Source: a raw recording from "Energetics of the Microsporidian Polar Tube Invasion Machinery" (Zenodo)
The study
The authors examine the energetics of the polar tube, the invasion apparatus of microsporidia. In this set, live Anncaliia algerae spores are filmed in a polar tube firing (germination) assay in medium with 0, 0.5, 1, 2, 3 or 4% methylcellulose, which raises its viscosity.

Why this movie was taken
It is spore 12 of the 0% (control) condition, one of many single-spore clips collected to compare behaviour across viscosities. It is one greyscale channel of high-speed transmitted light (exact contrast method uncertain), with no fluorescent marker; brightness reflects refraction and focus. Single view, 55.6 µm wide by 18.1 µm high, 0.0762 µm per pixel after 2x enlargement. 176 frames, 7.59 ms apart (about 132 per second), 0 to 1.33 s. Time 0 is only the clip start; the germination trigger, its timing and the temperature are unknown. The authors cropped the clip in space and time around one spore, so other spores and their tubes may be in view and events outside the crop are lost. All frames were kept, lightly smoothed, with a fixed nonlinear contrast curve that boosts faint detail.

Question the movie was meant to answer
In medium without added thickener, what do the spore and its polar tube do over time, and how fast?

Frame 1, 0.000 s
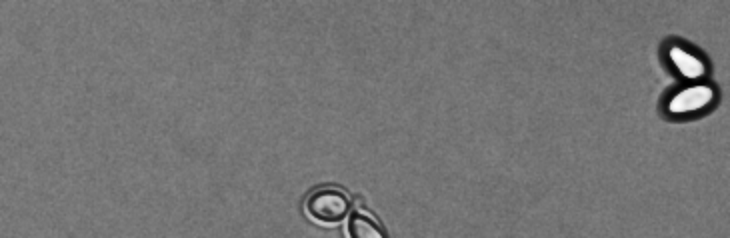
These are spores of the microsporidian *Anncaliia algerae*, an obligate intracellular parasite. Each spore has a protein and chitin wall enclosing the infectious sporoplasm, a posterior vacuole and a long polar tube coiled beneath the wall and attached to an anchoring disc at the apical end. From other work, germination is thought to begin with water entry and rising internal pressure. The wall then gives way at the apex and the tube shoots out, probably by turning inside out, reaching many times the spore's length within about a second or two. The sporoplasm squeezes through it and emerges at the far end, which in an infection could be inside a host cell. This control, without methylcellulose, asks how quickly that happens when external drag is low.

At this moment no polar tube is visible outside any spore. The touching pair, each roughly 4 µm long, are strongly refractile, as expected of intact spores still packed with dense contents, although any pressure build-up inside would not show. The other two have thin outlines and interiors close to the medium in brightness, so they have probably already discharged and are emptied walls; a different focal height could contribute. The still image cannot tell which intact spore will fire.

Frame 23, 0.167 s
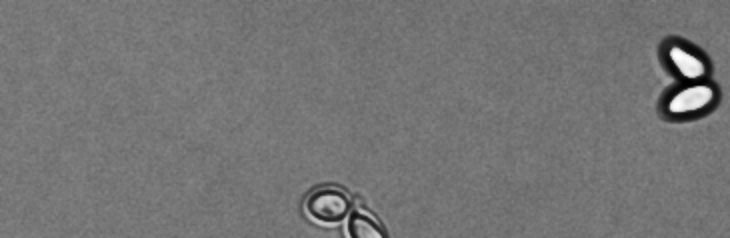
Neither refractile spore has fired by 0.167 s. Both keep the same outline, brightness and position, and no tube crosses the surrounding medium, so the wall is still closed and the sporoplasm still held inside, as far as this contrast can show. Any water entry or pressure rise is either too small to change a spore's shape, since the chitin-backed wall is stiff, or has not yet begun; the images cannot separate these.

The spores do not visibly jiggle or drift in this thin medium, so they are probably stuck to the glass. That would give a firing tube a fixed base to push from. The two pale spores are also unchanged, which fits emptied walls but does not prove it. This interval therefore serves as a resting baseline: extrusion, if it comes, starts later than 0.167 s on the clip's clock, which says nothing about the delay since the germination trigger.

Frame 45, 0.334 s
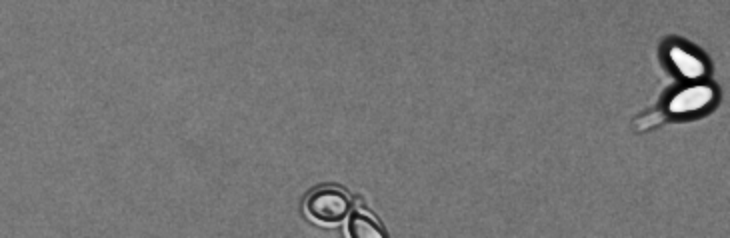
One of the touching refractile spores has now begun to germinate: its apical wall gave way between 0.251 and 0.281 s, and the polar tube is emerging into open medium. The tube first shows as a stub about 1 µm long at the spore's end, then extends straight along the spore's long axis to roughly 2.5 µm by 0.334 s. That averages about 30 µm/s, well below the peak speeds above 100 µm/s reported for this species, so this is probably the start-up phase, though the tip is too blurred to judge acceleration.

The tube is probably everting, with new material passing through its core and turning outward at the tip, but the images cannot resolve this. Its apparent width, near 1 µm, exceeds the known tube diameter, probably because of defocus. The spore neither recoils, which supports attachment to the glass, nor dims or shrinks, so most of its contents are probably still inside. Its neighbour remains undischarged.

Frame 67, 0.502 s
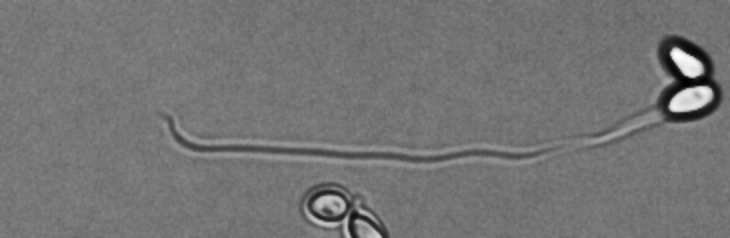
The germinating spore is now in the fast phase of firing: its polar tube lengthens from about 2.5 to roughly 40 µm, near ten spore lengths. The tip first advances at about 100 µm/s until 0.418 s, then accelerates to nearly 500 µm/s on average between 0.448 and 0.486 s, above the 300 µm/s quoted for this species (PMC10468886). It slows to roughly 200 µm/s by 0.502 s as it turns. These are minimum values, since the tube's changing contrast suggests that it crosses focal planes.

Bends laid down by the passing tip mostly stay in place while new tube appears beyond them. The outer shaft therefore does not slide forward; growth occurs at the tip, as expected of eversion. Shaft drag would then matter less, though tube moving inside the shaft still costs energy. By 0.502 s the tip has hooked sharply sideways, for reasons unclear.

A small dark spot appears near the spore's posterior, perhaps from rearranging contents or an expanding vacuole. The spore keeps its size and dims by only a few percent, so most of its sporoplasm is probably still inside. The neighbour remains unfired.

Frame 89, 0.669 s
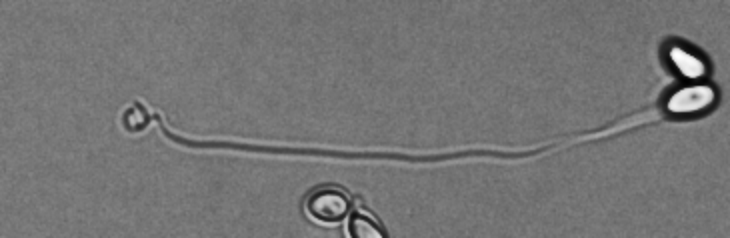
Polar tube elongation is now slowing almost to a stop, and the end of the tube is winding into a compact coil. The tube adds about 5 µm by 0.532 s, roughly 160 µm/s, then only about 3 µm more by 0.669 s, near 20 µm/s. These are minimum values, since gaps in the loop suggest it crosses focal heights. Most of the tube has therefore probably everted, although growth along the viewing axis could hide some.

The new segment first zigzags, then curls into a loop about 2 µm across, while the long shaft stays in place. The last-formed tube may be less straightened as driving pressure falls, may keep some of its packed curvature, or may have met the glass. The loop reads as coiled tube rather than emerged sporoplasm.

The germinating spore stays bright and full-sized, so bulk transfer of sporoplasm has probably not happened. Its dark spot, now clearer and nearer the middle, weakens my posterior-vacuole suggestion. The neighbour stays unfired.

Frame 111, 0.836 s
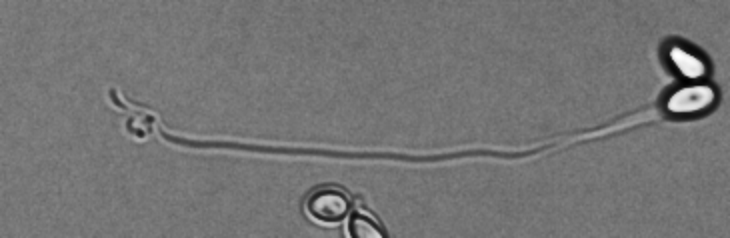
The polar tube has not stopped. It grows past the loop in short bursts, adding at least 3 µm by 0.836 s, about 17 µm/s on average and far below its peak of nearly 500 µm/s. My "almost to a stop" was therefore premature, and the loop is not the tube's end. The tip advances at roughly 20-25 µm/s until 0.722 s, largely pauses in projection, creeps forward, then runs at nearly 40 µm/s after 0.806 s while turning away from the shaft.

The dark, dot-like tip during the pauses suggests growth along the viewing axis, so the stop-and-go may be partly apparent. Slow, irregular eversion could also reflect falling driving pressure or greater resistance around the tight bends. The loop shifts by about half a micrometre, then holds still while new tube appears beyond it, again supporting growth at the tip.

The spore remains bright and full-sized, and no sporoplasm has emerged, so bulk cargo transfer probably still lies ahead. The neighbour remains unfired.

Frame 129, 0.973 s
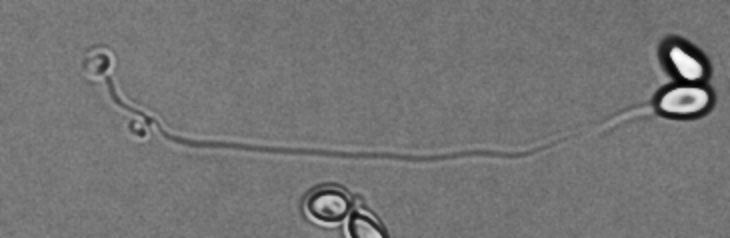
The polar tube now appears to be delivering sporoplasm. After creeping under 1 µm to 0.859 s, its tip stalls until 0.927 s, then jumps about 1.2 µm in two frames, partly as its end segment straightens, and carries a small knob at 0.942 s. The knob becomes a rounded body about 1 µm across by 0.950 s and roughly 2 µm by 0.973 s. A swelling droplet fits membrane-bound cargo leaving an open tube better than another coil, though no marker confirms its identity. Over the same 30 ms the whole shaft loses about 30% of its contrast while the pale spores look unchanged, so cargo leaving the tube is likelier than a change of focus.

The spore changes mostly after the droplet appears: by 0.973 s its central dark area enlarges and its interior dims slightly. Some cargo had therefore probably already entered the tube, making spore brightness a poor guide to transfer and my "still ahead" reading doubtful. The dark area may be an expanding vacuole or space replacing lost contents.

From about 0.965 s the spore also tilts and moves about half a micrometre toward its tube, so its attachment is looser than I assumed. Meanwhile the loop partly unwinds. The neighbour remains unfired.

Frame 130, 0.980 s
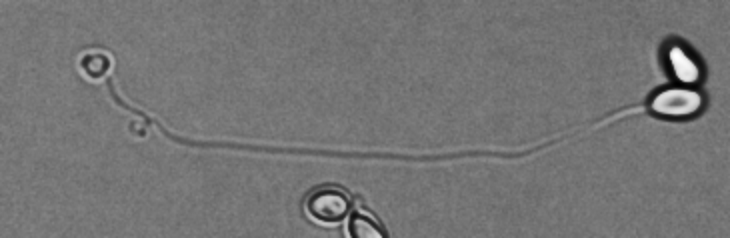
Sporoplasm delivery appears to continue, and within a single 7.6 ms frame the germinating spore is pulled toward its own tube. It slides about half a micrometre along its long axis, roughly 70 µm/s, tube end leading, and the touching neighbour pivots with it, so the two are probably stuck to each other more firmly than to the glass. Recoil from forward-driven cargo should push the spore the opposite way; shortening or released tension in the tube is likelier, and rapid shortening once the sporoplasm is released is known from other recordings (PMC10468886). The middle of the shaft holds still, but the tube also begins to straighten at the bend next to the loop, so tightening may act at both ends.

The shaft keeps fading along its whole length, to nearly 60% of its contrast before delivery, as expected if cargo is clearing it. At the tip, the droplet becomes a rounder, closed ring about 2 µm wide, as expected of a membrane-bound body still filling. Inside the spore, the dark area lengthens toward the apex while the outline stays the same size, fitting contents leaving a stiff wall or a vacuole expanding behind them. The neighbour remains unfired.

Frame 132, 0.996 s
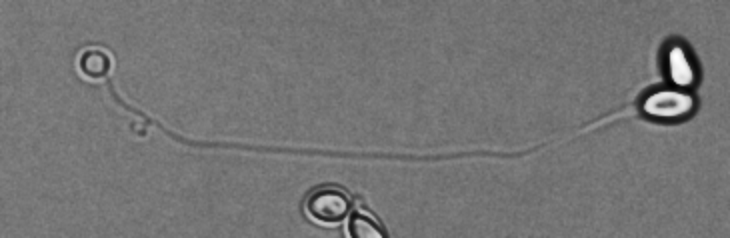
The tube is still drawing the germinating spore forward, but more slowly. The spore moves another 0.7-0.8 µm along its axis, tube end first, at about 55 µm/s and then nearer 40 µm/s. The stretch of tube beside it loses its arch and straightens, as does the bend next to the loop, while the long shaft between stays put. A tube pushed by its spore should bow, so straightening favours tension or shortening, although tilting out of the focal plane could also shorten its projection. Elastic relaxation as cargo leaves fits well, since the shaft has now faded to below half its contrast before delivery.

The neighbour's far end barely moves while its touching end is dragged along, so it swings upright like a tether and may be holding to the glass there. It remains unfired.

At the tip, the probable sporoplasm rounds into an even ring and widens from about 2.0 to 2.2 µm, so filling continues, and membrane tension may be smoothing it. The spore's dark interior sharpens without wall collapse, consistent with continued emptying or vacuole expansion.

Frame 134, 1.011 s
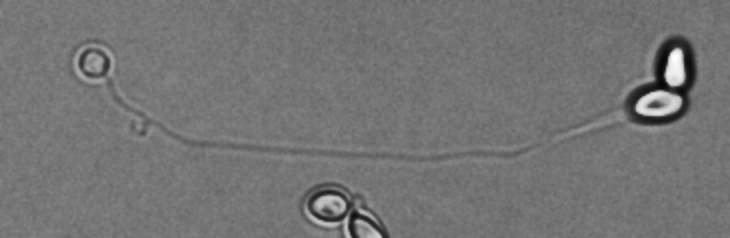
The tube is still drawing the germinating spore forward, and the slowing I reported was only temporary. The spore creeps about 0.2 µm by 1.003 s, near 25 µm/s, then jumps about 0.5 µm in the next frame, near 70 µm/s. That uneven pace suggests stick-slip, with adhesion to the glass or neighbour holding until the pull exceeds it. The spore's long axis also swings toward the tube's line while the stretch beside it stays straight and shortens in projection. Both favour tension over pushing by the spore, though tilt could contribute.

The undischarged neighbour again pivots about its nearly fixed far end as its touching end is dragged along, strengthening the tether interpretation.

The probable sporoplasm still grows, from about 2.2 to 2.35 µm wide, mainly away from the tube's mouth, as expected of a droplet filling from that point. The shaft fades further, to about 40% of its contrast before delivery, so most cargo has probably cleared it. Inside the spore, the dark area changes from a narrow slot to a broader wedge without wall collapse. Continued emptying or vacuole expansion could do this, but so could the spore's rotation.

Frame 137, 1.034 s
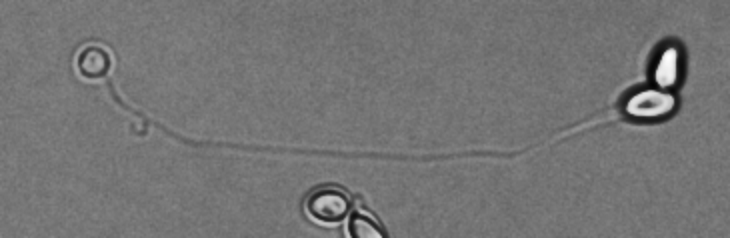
The tube is still reeling in its spent or nearly spent spore, now at a steadier pace. The germinating spore advances about 0.65 µm in three similar steps, near 28 µm/s, without the earlier jumps. This stretch therefore gives no support for stick-slip and fits a smoother pull against fluid and surface drag. In watery medium, fluid drag at this speed should be only about 1 pN, more near glass, so slight elastic tension in the tube could suffice if adhesion is weak. The proximal tube shortens in projection without bowing, while the bend beyond it and the distal shaft stay fixed.

The undischarged neighbour's far end now follows by about 0.4 µm, mostly after 1.018 s, while its touching end moves about twice as far. My nearly fixed tether is therefore slipping, or was never firm.

The probable sporoplasm widens slightly more, to about 2.5 µm, but the shaft hardly fades further, as if little cargo remains in it. Shortening thus continues after the tube has largely cleared, which favours relaxation of the tube itself over a direct push or pull from passing cargo. The late droplet growth could be residual filling or uptake of water. The spore's dark interior shows no clear change.

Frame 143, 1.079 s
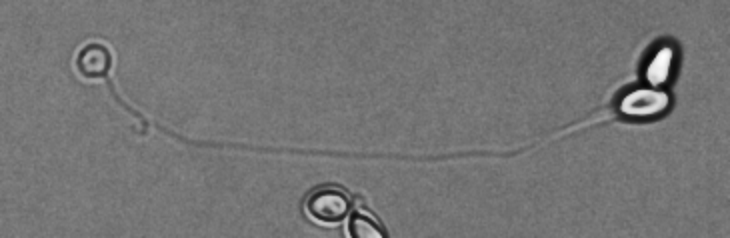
The tube's pull on the germinating spore is fading. The spore advances about 0.45 µm, tube end first, near 10 µm/s compared with 28 µm/s in the previous interval, and without clear jumps. What I called a steadier pace now looks like part of a decline, as expected if stretched tube is relaxing toward its rest length against drag. A growing hold from the glass or the neighbour could also slow it. The proximal tube shortens in projection by a similar amount and stays straight, so some tension probably remains, while the distal shaft shows no clear shift.

The undischarged neighbour leans further: its touching end follows the germinating spore, but its far end moves only about 0.3 µm, so it still trails as a partly held passenger.

The probable sporoplasm widens from about 2.5 to 2.7 µm although the tube's contrast has levelled off, so it may be swelling with medium as much as receiving cargo; a change in its own height could add to the apparent width. A central dot has become clearer, but focus could produce this, so it is not evidence of a nucleus. The spore's dark interior hardly changes, so any remaining cargo transfer is too small to see there.

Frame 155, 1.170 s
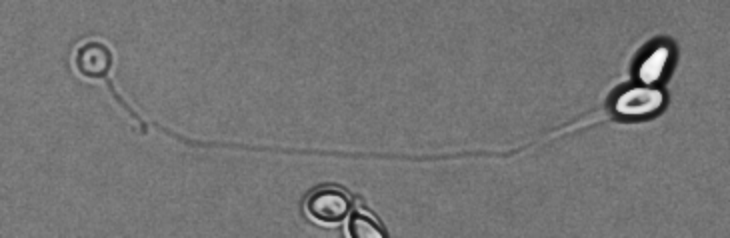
The tube's pull on the germinating spore is dying away. The spore still advances tube end first, but by only about 0.4 µm: roughly 6 µm/s until 1.110 s, then nearer 3 µm/s. This continuing decay supports relaxation of a stretched tube against drag, although increasing adhesion could produce it too. The touching neighbour pivots mainly before 1.094 s, then only slightly, and remains unfired.

The distal tube is also changing. Between the old loop and the probable sporoplasm, its arc straightens while the loop's remaining hook shrinks to a small dot. The droplet stays attached in place, so the tube is probably still losing slack at this end as well, though tilt or focus could exaggerate it. This extends the straightening seen earlier beside the loop and suggests that shortening is not confined to the stretch near the spore.

The droplet's growth slows, from about 2.7 to 2.85 µm, and the spore's dark interior shows little change beyond what slight rotation could cause. Bulk sporoplasm transfer has probably finished, with the droplet perhaps still taking up water.

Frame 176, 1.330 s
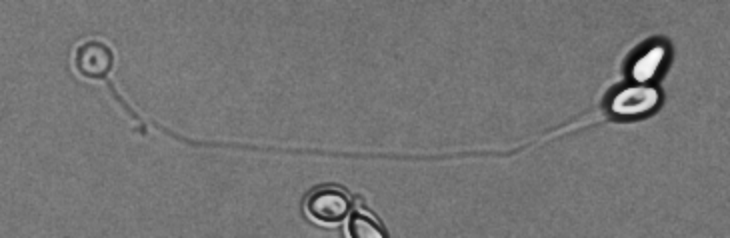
The tube's pull on the germinating spore has nearly run out. The spore advances about 0.3 µm, near 3 µm/s until 1.246 s and then about 1 µm/s, close to what can be measured here. This tail fits tension relaxing against drag, although growing adhesion remains possible. The undischarged neighbour leans about 5° more, mostly before 1.224 s, with its touching end moving about twice as far as its far end; it then nearly stops with the pull.

The shaft, the small hook and the probable sporoplasm stay in place, so the distal tightening has not visibly continued. The droplet remains a closed ring, now close to 3 µm wide and fainter, still at the tube's tip, and its release is not seen. In other work it stays attached for minutes (PMC10865828). Its last slight widening is small enough to be swelling or focus.

The germinating spore keeps its shape and remains far more refractile than the pale walls, so complete emptying is not shown. In this control, the tube emerges by about 0.28 s and the probable cargo appears by 0.95 s, about 0.7 s later.

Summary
An *Anncaliia algerae* spore stores its invasion tube coiled inside a stiff wall. Pressure is thought to evert the tube and drive the sporoplasm through it. Here the spore rests until its apex opens between 0.251 and 0.281 s. The tube starts near 30 µm/s, reaches about 100 µm/s, then nearly 500 µm/s, and is roughly 40 µm long by 0.502 s. The laid-down shaft mostly stays in place while new tube appears at the tip, as expected of eversion. Elongation then falls to about 20 µm/s, with coiling and pauses, stalls near 50 µm at 0.86 s, and jumps about 1 µm more just before cargo appears. A droplet, probably sporoplasm, caps the tip by 0.950 s. It widens to about 2.2 µm by 0.996 s and close to 3 µm by the end, while the whole shaft fades to about 40% of its contrast by 1.01 s and a dark region enlarges inside the spore. From about 0.965 s the tube draws the spore forward by roughly 4 µm, at up to 70-80 µm/s, decaying to about 1 µm/s by 1.330 s, probably as tension relaxes. The touching neighbour is dragged along but never fires.

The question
The movie answers this partly. Tube timing is clear: no tube at 0.167 s, a stub at 0.281 s, about 40 µm by 0.502 s, slow growth to about 0.86 s, and a last short jump at 0.93-0.94 s. Most extension therefore takes about 0.25 s, with a slow tail of about 0.35 s. Lengths and speeds are minimum values, because the tube crosses focal planes. Cargo arrival, by 0.950 s, is inferred without a marker from the droplet's form and growth and from the tube's simultaneous fading. The spore's later pull toward its tube is clear from 0.965 to 1.330 s. One control spore cannot show how viscosity matters, and neither the trigger time nor droplet release is seen.

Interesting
1. The spore is pulled toward its tube after the droplet appears. Polar tubes are known to shorten rapidly once sporoplasm is released (PMC10468886, PMC10931468), and another control spore filmed the same way moved about 1 µm toward its tube after its droplet formed. The tube may be elastic and stretched by pressure or cargo. I am sure of the movement, moderately sure of tension. Cutting the tube by laser during the pull should stop it and make the cut ends retract.

2. The tube loses over half its contrast between 0.94 and 1.03 s, along its whole length and as the droplet fills, while the pale spores stay unchanged. A tube emptying of cargo would do this, and in *Vairimorpha necatrix* empty tubes are narrower than filled ones (PMC10931468). Two other controls also fade as their droplets form. My confidence in emptying is moderate; narrowing itself is below the resolution here. Fast volumetric imaging with labelled tube wall and sporoplasm membrane would test it.

3. The spore stays full-sized and refractile although a droplet roughly comparable to its own volume has emerged. An expanding vacuole or inflowing water may replace the lost contents; in *Nosema bombycis* the posterior vacuole expands and stays behind (PMC10865828). The droplet keeps widening and grows fainter after the tube's fading has levelled off, so it may itself swell in the medium. My confidence is moderate that the wall does not collapse, low on the cause. Vacuole and nuclear dyes, a volume marker, and media of different osmolarity would test this.

